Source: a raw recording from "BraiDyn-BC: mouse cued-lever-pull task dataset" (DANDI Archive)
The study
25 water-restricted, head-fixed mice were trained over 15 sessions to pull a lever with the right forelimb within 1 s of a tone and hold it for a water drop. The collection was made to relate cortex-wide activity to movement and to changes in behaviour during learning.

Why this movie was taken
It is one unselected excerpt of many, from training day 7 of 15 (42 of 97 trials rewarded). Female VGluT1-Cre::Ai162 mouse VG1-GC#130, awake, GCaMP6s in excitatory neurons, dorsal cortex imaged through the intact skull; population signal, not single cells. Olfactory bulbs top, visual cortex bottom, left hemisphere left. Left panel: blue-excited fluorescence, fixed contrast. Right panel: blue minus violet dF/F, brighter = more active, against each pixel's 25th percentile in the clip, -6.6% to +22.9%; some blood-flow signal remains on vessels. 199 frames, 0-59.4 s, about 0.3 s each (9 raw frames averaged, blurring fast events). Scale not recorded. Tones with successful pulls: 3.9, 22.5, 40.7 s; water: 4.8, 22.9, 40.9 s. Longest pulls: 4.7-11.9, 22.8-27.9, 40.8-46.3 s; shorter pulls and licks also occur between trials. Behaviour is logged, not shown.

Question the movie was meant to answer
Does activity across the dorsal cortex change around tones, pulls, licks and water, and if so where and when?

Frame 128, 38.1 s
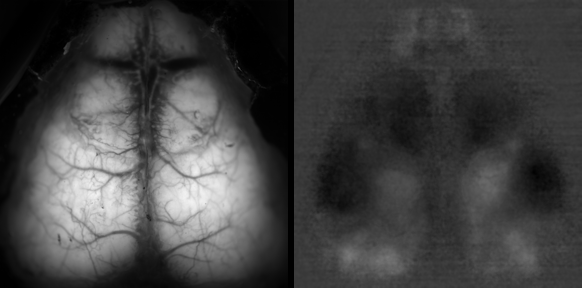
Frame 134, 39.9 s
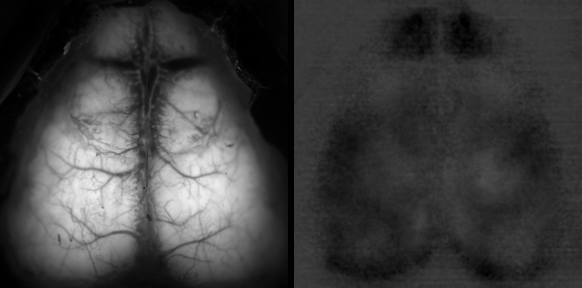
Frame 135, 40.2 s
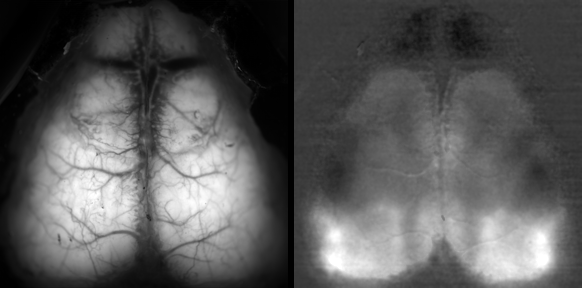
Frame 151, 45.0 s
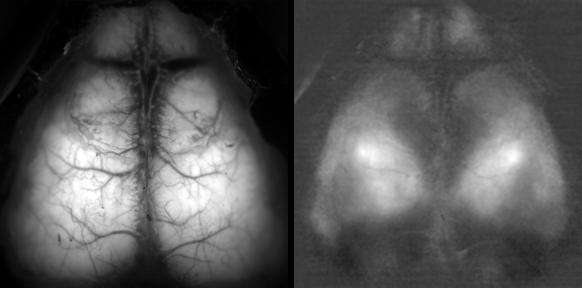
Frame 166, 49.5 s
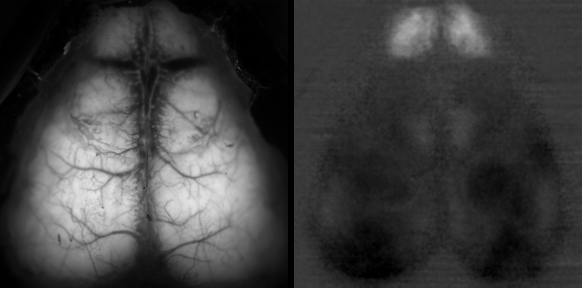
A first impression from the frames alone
Abrupt bilateral visual burst before the third tone. Seen: within one 0.3 s frame, nearly all of posterior cortex goes from slightly below reference to among the brightest signals in the clip. It has matching lateral foci, retrosplenial cortex joins, and it stops sharply at the somatosensory border. The tone is logged at 40.7 s and the pull at 40.8 s, so the burst at 40.2 s precedes both. No other bout in the clip begins this way. Bulbs and presumed barrel cortex stay low and off-brain areas do not brighten, which argues against a global light artefact. Inference: an eye movement, blink or light change, or a spontaneous bilateral event. The earlier notes report similar bursts the day before, so it may recur.

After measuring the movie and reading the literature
Both visual cortices flare before the tone
About half a second before a go-tone, with nothing logged to cause it, the visual areas on both sides of a mouse's brain brightened together within a third of a second; similar flares appear twice the day before and once in another mouse, and their cause is unknown.

The tests that would name the cause (eye video, raw frames, violet channel, light record) could not be run here, so only the burst itself is shown.

The mouse is near-still before its third tone when both occipital cortices light up. Visual cortex rises by 19% dF/F between frames 134 and 135, nearly three times the next largest step in the clip, and is the only one of 198 steps above 6% over posterior cortex. Frame 135 covers 40.2-40.5 s, before the 40.7 s tone and 40.8 s pull.

It looks biological. Blue fluorescence alone rises 18-19%, the olfactory bulb only 2.5%, and there is no measurable image shift. Left and right maps correlate at 0.93. Averaging nine raw frames can make a 0.1-0.3 s rise look like one step and hides any spread between areas, but cannot create a 19% rise. Excerpting sets the baseline, not the step in blue. Part of the later retrosplenial and midline signal is vascular. The border is graded, and barrel cortex is low only in the first frame.

Four of 1,188 steps across six clips match in size and map: this one, two in the same mouse a day earlier, and one in another mouse. That is 2 of 4 mice, and none in the day-15 clip. The time course is less consistent. Two of four start from baseline; day-6 frame 103 follows frontal activity, and only the main event is followed by a large somatosensory and motor rise. Smaller steps often share the map, so it may simply be the common occipital pattern at unusual strength.

The cause is untested. Recording was in darkness with the eyes shielded. Bilateral ongoing activity is well known, and saccades drive mouse V1 without retinal input. I favour an internal event, perhaps at a change of state, at about 55%. The load sensor rises from 0.2 to 1.2, but in 2 s bins that include the pull. A light leak, or eyelid movement in stray light, remains possible. So does interictal-like activity: this burst is long (1.2-1.7 s) and posterior, unlike typical published events, but both day-6 matches are brief (0.6-0.8 s). The authors state that their animals showed no such activity; I could not see their supporting figure.

The passages of the source I read do not describe the burst. The nearest paper I opened is PMC6510533; what remains new is an abrupt, occipital-wide example, not a new kind of activity.

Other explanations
1) Light reaching the eyes (box leak, rig light, or eyelid/eye movement in stray excitation light), about 22%. For: visual-dominant, full-field, bilateral, abrupt. Against: darkness, opaque cement and a light shield; 850/910 nm camera lights; no logged light. Not testable here.
2) Interictal-like event of a GCaMP line, about 15%. For: Ai162 is tTA-driven GCaMP6s; the day-6 clip of this mouse has 20-30% bilateral events only 0.4-0.8 s wide, and both of its map-matched events fall in that brief class (0.6-0.8 s). Against: the main event is 1.2-1.7 s wide; the main clip has 0 region-peaks >15% narrower than 0.7 s against 253 in the day-6 clip; published events are mainly anterolateral and usually weak in visual cortex; the authors say their mice showed no such signs, citing Fig. S2. The 0.3 s averaging blurs the test; no electrophysiology.
3) Tone expectation, or tone response with a clock error, about 5%. Against: no burst at the other two tones.
4) Illumination flicker, motion, splice or failed blood correction, about 3%. Against: checks. It does contribute to midline and RSC brightness in 136-137.

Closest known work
PMC6510533 (passages opened), the nearest: bilateral ongoing activity over dorsal cortex, by voltage and calcium imaging, without visible body or eye movement. Same: spontaneous, symmetric, includes visual cortex. Differs: ongoing fluctuations in a visual task. Left as new: only the abrupt, isolated, occipital-wide form in this dataset.
PMC9534749 (passages opened): saccade-triggered non-visual V1 input, persisting in TTX-blinded mice. Differs: single units, no bilateral map.
PMC5604087 (passages opened): interictal-like events in GCaMP lines, nearly always symmetric, occasionally visual or retrosplenial. Differs: mainly anterolateral.
PMC7142160 (abstract only): posterior association areas during learning in the dark; stimulus-locked.
PMC12307678 (source, passages opened): event not described in those passages.

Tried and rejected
Whole-field light step, motion, duplicates, saturation. Tone response (0 of 2 other tones). Brief interictal-type kinetics for the main event, though not for the two day-6 matches. Visual-first spread as a general rule: 1 of 4 events. Small steps also resemble the map: 8 of 198 in the main clip and 13 of 198 in the day-6 clip reach r>=0.7, and day-6 frame 117 reaches 0.87 with a 3.3% jump, so the map itself is not unique to bursts. Best-of-many alignment was not counted. Ten searches found no paper on this map in darkness.

